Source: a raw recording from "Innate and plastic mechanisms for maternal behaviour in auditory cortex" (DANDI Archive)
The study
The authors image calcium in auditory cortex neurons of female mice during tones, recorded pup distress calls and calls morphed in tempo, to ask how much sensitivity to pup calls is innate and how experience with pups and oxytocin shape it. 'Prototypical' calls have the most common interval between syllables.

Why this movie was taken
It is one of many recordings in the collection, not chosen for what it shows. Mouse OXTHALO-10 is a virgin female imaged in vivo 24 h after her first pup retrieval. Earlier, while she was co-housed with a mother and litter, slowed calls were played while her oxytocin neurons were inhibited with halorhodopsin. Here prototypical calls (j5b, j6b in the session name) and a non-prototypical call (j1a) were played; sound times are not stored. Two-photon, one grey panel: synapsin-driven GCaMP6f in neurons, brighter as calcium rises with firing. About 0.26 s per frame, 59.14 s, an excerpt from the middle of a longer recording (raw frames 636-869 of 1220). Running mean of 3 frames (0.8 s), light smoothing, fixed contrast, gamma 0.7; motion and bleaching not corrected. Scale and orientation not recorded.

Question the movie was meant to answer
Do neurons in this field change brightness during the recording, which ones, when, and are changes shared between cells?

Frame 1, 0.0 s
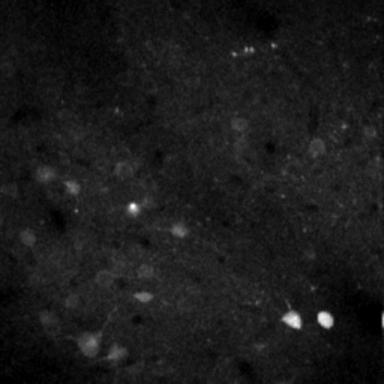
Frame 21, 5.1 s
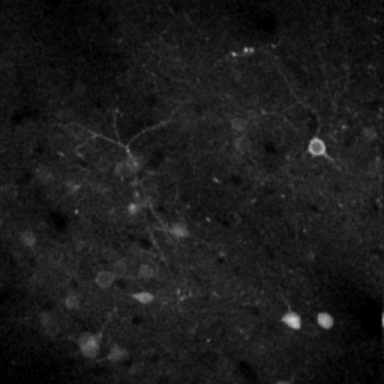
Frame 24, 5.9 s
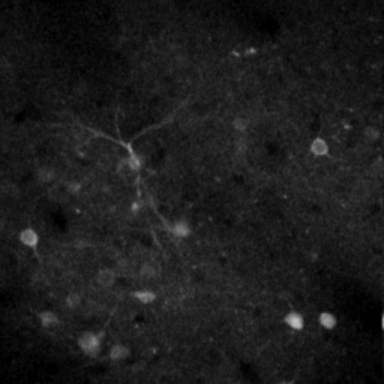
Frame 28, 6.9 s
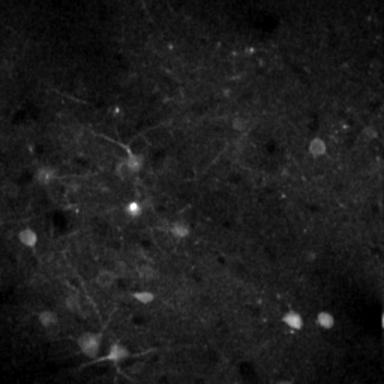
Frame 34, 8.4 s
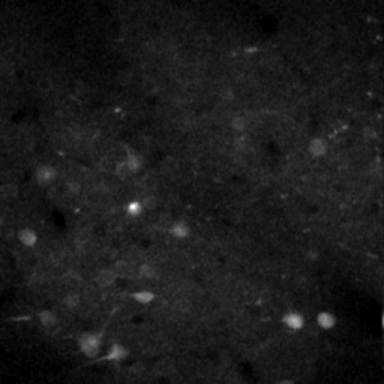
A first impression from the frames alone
The adjacent filled neurons switch from a shared decline to opposite calcium changes. Frames: both cells dim from 0 to about 12 s. The left cell then saturates from about 14.5 s while the right stays low. When the right cell bursts at 40.7 s, the left leaves saturation within about 1.5 s. At 51 s the right rises as the left dims, at 53.5-55 s the left rises as the right fades, and at 59.1 s the right rises and the left does not. The notes report these one at a time, and only the 53.5-55 s exchange is called opposite. Inference: an alternating sequence could reflect mutual or shared inhibition, or different preferred inputs. A slow tilt or depth drift that favours one soma over the other is the main rival, and there are few cycles.

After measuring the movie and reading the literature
Neighbouring neurons: no clear sign of opposition
Two bright side-by-side neurons in one mouse's auditory cortex seem to take turns, but most of the pattern is each fading slowly after its own bursts, and the minute of film shows no strong effect of one on the other, though a weak effect could not be detected.

Two bright neurons lie side by side in auditory cortex of a female mouse while pup calls were played. The first reader saw them decline together, then change in opposite directions, and proposed inhibition or different inputs.

First, what could not be tested. Sound times and the remaining frames are unavailable, and nobody stimulated either cell. The correlation of rates of change is close to zero, but it also misses an injected 80% suppression, so it does not show independence.

The brightness changes are there. Both cells dim for 12 s. The left has a long active bout from 13 s while the right stays dim; the right rises near 40 s, 50 s and at the end; the left has a small event at 53-55 s. Dendrites and rim light up with the rises, so most are calcium events, not focus changes.

The proposed switch is weaker than it looks. The left cell was fading from about 34.5 s, and its slope in unclipped pixels was the same before and during the right cell's burst (-0.139 and -0.138 per second). Clipping hid that decline, and a small movement at 42 s added a step. Over 3 right-cell events the left cell's decay does not steepen more than at placebo times (p 0.38-0.43); over 4 left-cell events neither does the right cell's (p 0.50-0.78). The left-cell test would have found average suppression of 60% or more, but not 20-40%.

Some measurements point the other way. Whole-trace correlation is -0.59, second lowest of 66 pairs; simulated independent trains reach it in 1.8% of runs, though shifting the real traces gives p 0.06 one-sided and 0.18 two-sided. One of eight activity proxies reached p 0.04. The right cell's early decline continues as predicted if its baseline is fixed, but falls below prediction if it is left free. Two of three right-cell events are followed by a somewhat steeper left-cell fall.

I therefore favour differently timed events with slow decay, without strong coupling, at about 70%. Different preferred calls could set the times, and weak inhibition remains possible. Slow nuclear signal may lengthen the right cell's decay, but only one of two bursts shows this clearly.

Smoothing could not create these bouts; the choice of excerpt strongly affects the correlation, which runs from +0.92 to -0.67 by window. None of the five other movies can retest the pair.

The source paper could not be opened. That blurred calcium traces bias correlations in auditory cortex is already stated (PMC8354639), and neighbouring neurons are known to differ in response (PMC5830453). Beyond this single example, nothing new is left.

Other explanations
1. Different preferred inputs or calls: about 15%, and compatible with the main explanation. For: event times differ and three calls were played. Untested: no sound times.
2. Direct or shared inhibition: about 8%. For: whole-trace r -0.59; L fell while R rose at 40 and 51 s; 2 of 3 R events are followed by a steeper L fall in 2 s windows, the largest (-0.14 or -0.25/s at 49.5 s) within the placebo range. Against: no slope change across the 40 s burst, p 0.38-0.43 over 3 events. Suppression of 20-40% is not excluded.
3. Tilt or depth drift as the main cause: about 5%. For: small movements dip L (42 s), shift and reference signals explain 39% of L's variance and 18% of R's, and a new structure appears beneath L late in the clip. Against: R's ring and L's dendrites and thin process appear with the rises; partial r after regression is -0.49; r is -0.55 with displaced frames removed. The reference somata are active neurons, so the depth control is imperfect.
4. Display clipping: contributes, shown. It hides L's fluctuations and makes its exit look abrupt.
5. Bleaching: unlikely, since field mean is flat and both cells rise again.

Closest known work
Nearest: PMC8354639 (opened), mouse auditory cortex two-photon. It states that temporal blurring makes signal and noise correlation estimates from fluorescence highly biased. Same: the problem with correlating these two raw traces. Differs: trial-based, many cells, model-based. Nothing of substance is left as new; only this pair as an example.
PMC11905346 (opened): stimulating single auditory cortex neurons affects close neighbours positively and more distant ones negatively. Causal, many cells; scale is unknown here, so it cannot be mapped onto this pair.
PMC5830453 (opened): neighbouring auditory cortex neurons can respond differently to the same sound. Patch recordings, no alternation.
PMC9699699 (opened): nucleus-filled GCaMP6m neurons have abnormal signals. Somatosensory cortex, not pairs; R is only sometimes filled.
PMC6428564 (not opened, abstract): drifting baselines give spurious long-term correlations. A lead only.

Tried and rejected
Derivative correlation as evidence of independence: rejected, no power for suppression. A check's slope results at 1.5 and 2 s are invalid (a minimum-frames guard left few or no windows, giving false p 0.0); a check reruns them. Lagged derivative correlation within 3 s: -0.04 to -0.16, no standout peak. Cross-animal surrogates: only 7 of 90 traces are comparably slow, 1 of which reaches r <= -0.59 with L; too few for a null. The simulated null uses event rates I assumed. Dendrite-box maximum for L: contaminated by passing puncta. Right-edge bright cell: cut by the frame, not interpreted.
Processing: raw data have a 3-frame running mean, 0.6 px smoothing, fixed contrast and a 59 s excerpt. Averaging blurs onsets by about a frame either way but cannot make bouts of many seconds. Contrast clips L. The single plane leaves axial motion only partly controlled. The excerpt choice strongly affects r, and the 0 s decline begins before the clip, so its cause is unseen.

